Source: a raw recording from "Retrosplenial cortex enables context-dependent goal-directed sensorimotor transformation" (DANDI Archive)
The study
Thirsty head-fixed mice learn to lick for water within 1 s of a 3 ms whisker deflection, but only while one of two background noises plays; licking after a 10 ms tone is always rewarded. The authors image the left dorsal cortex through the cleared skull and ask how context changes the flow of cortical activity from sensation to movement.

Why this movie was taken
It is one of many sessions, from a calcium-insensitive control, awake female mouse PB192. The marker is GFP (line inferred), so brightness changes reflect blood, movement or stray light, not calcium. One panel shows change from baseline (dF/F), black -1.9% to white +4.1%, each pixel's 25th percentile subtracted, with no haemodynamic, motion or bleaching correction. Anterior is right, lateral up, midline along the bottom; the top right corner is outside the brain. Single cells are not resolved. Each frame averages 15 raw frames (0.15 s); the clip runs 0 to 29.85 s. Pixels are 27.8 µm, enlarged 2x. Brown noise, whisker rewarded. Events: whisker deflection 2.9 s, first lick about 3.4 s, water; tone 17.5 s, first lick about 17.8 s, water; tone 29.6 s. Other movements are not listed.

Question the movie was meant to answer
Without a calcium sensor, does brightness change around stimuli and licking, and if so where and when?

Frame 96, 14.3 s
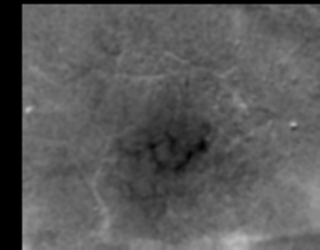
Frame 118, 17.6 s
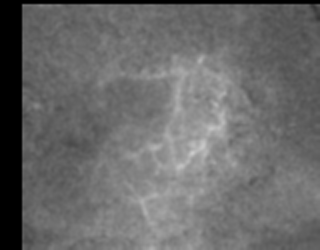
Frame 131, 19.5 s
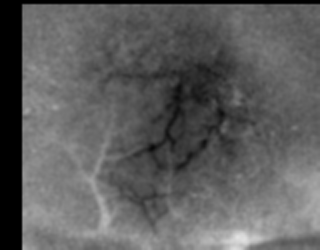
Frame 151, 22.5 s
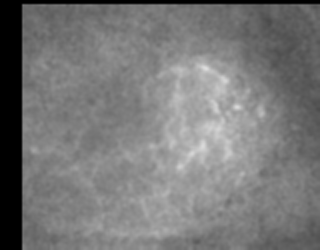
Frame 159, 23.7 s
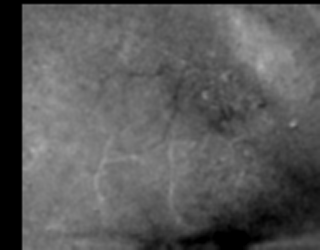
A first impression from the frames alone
Successive dilations use different parts of the same arterial tree: distal only near 14.3 s, mainly proximal near 24.1 s. Seen: at 14.3 to 14.4 s the distal looped branches turn black while the lateral horizontal segment stays slightly brighter than tissue. At 24.1 s the lateral segment, central trunk and anterior-central trunk are black while the distal loop is only dim. At 19.5 s both parts darken. At 5.1 to 5.8 s the distal tree darkens but the posterior part of the lateral segment hardly does. Known: local activity relaxes nearby vessels, and dilation can be conducted upstream. Inference: movements of different body parts may engage different territories, or conducted dilation may reach the trunk only in some bouts. A proximal dilation without a strong distal one is the less expected case. The notes describe changing order, but not this near-inversion of spatial pattern.

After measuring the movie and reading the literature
Artery branches darken unevenly in two bouts
In one awake mouse, different branches of an artery network look darkest at two moments of a 30-second clip, but when each is measured from its own starting brightness the later event is a broad darkening that includes the outer branches, so it is not evidence that an artery widened upstream without its downstream branches.

The claim that an artery dilated mainly proximally near 24.1 s, with its distal branches spared, did not survive the most direct test available. Each segment was compared with its own preceding bright peak. Lateral segment, trunk, loop and distal anterior branch fell by 3.8, 4.75, 3.6 and 4.7%. The proximal-minus-distal difference in contrast was matched or exceeded in 3 of the 8 other bouts measured in two sessions of this mouse, and limb tissue darkened as much as barrel tissue. The proximal segments touch the display's black limit, so some proximal excess may be hidden.

What the first reader saw is nonetheless present in brightness levels. Near 14.5 s the distal branches over probable limb cortex are black while the lateral segment and trunk are not; near 24.15 s the order is reversed. The level index takes its two extremes, +0.55 and -0.53, in these bouts among 9 dark runs. Displacement scores match at the two times and displacement explains 19% of the index, but 5.3% of displacement-matched frame pairs differ as much, so the single comparison is borderline.

The anatomy also needs correcting. The anterior 'trunk' at 24.1 s is a separate vessel, artery or vein, and the lateral segment looks like a sister branch, not the feeder. This rests on brightness changes, not an angiogram.

The best reading is a limb-weighted blood-volume rise at 14.5 s and a broad one at 24.1 s, the latter starting when the distal branches were brighter and probably less dilated. Cause and mechanism are untested: no movement film, diameters or flow direction were available. The level inversion was seen in 1 clip and in 0 of 3 others opened.

Processing: the per-pixel percentile is a constant and cancels between the two times, but it sets what looks black in a single frame. Averaging 15 raw frames hides ordering below 0.15 s. Smoothing cannot swap distant segments. Excerpting matters most: these bouts were picked by eye from 3,000 of 619,414 raw frames, without a wider count.

The passages read in the source paper show GFP controls only as stimulus-locked averages and do not discuss arteries. Selective engagement and spread of arterial dilation (PMC12337775) and independent behaviour of neighbouring arterioles (PMC12361817) are published. What is left is one example, useful mainly as a warning that a single dF/F frame shows level, not change.

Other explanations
1. Territory switching by neurovascular coupling, limb then whisker and face cortex (about 25%). FOR: matched difference map shows blue over limb and red around the lateral segment, trunk and anterior vessel; lateral segment ends near whisker S1. AGAINST: that map compares levels; by fall, limb tissue darkened as much as barrel tissue at 24.15 s. Test needed: filmed paw, jaw and whisker movements over many bouts; cannot be run on these files.
2. Conducted dilation reaching the trunk in some bouts only (about 5%). FOR: the trunk's level is dark at 24.1 s and less so at 14.5 s; conduction is established. AGAINST: distal branches fell too; the lateral segment looks like a sister branch. Tests needed: diameters and flow direction; cannot be run.
3. Movement, focus or stray light (about 8%). FOR: broad anterior-medial and midline darkening near 24 s; 5.3% of matched pairs differ as much. AGAINST: matched scores; residual index keeps its sign.
4. Clipping or the per-pixel percentile (about 2% as the cause of the level inversion). Clipping understates it; the percentile offset cancels between times.
The anterior vessel as vein or artery is a separate, undecided question (about 40% vein).

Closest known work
Nearest opened: PMC12337775 (passages): activity-evoked dilation selectively engages arterial elements upstream of the active site, and spreads at about 4 mm/s in awake mice. Same: uneven engagement of one network. Differs: controlled stimuli and measured dilation; here two spontaneous bouts seen as GFP darkening. PMC12361817 (passages): cerebral vasomotion is patchy and neighbouring arterioles may oscillate independently, which would allow uneven starting states. PMC7481125 (passages): retrograde dilation in awake pial arteries, haemoglobin response about 1.6 mm/s. PMC12119086 (passages): GFP signals from blood differ by cortical region and behaviour, including widefield. PMC11931294: abstract only. Left as new: only this instance, two bouts of one mouse with inverted brightness levels; no new mechanism.

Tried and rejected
My first version favoured territory switching at about 75%; the fall-based test and tissue boxes did not support it for the 24.1 s bout, so it was lowered. Regressing displacement components from the whole movie removed dilation signal and was not relied on; for completeness, in that version proximal contrast at 24.2 s still fell (-0.50, -0.31) while distal rose (+0.64, +0.70), but the same flip occurred at 19.7 s, where distal branches are plainly dark. Smoothed change maps showed the largest 24 s fall in anterior-central cortex, including the probable forelimb site, which also speaks against distal sparing. Taper and artery-or-vein identity unresolved.

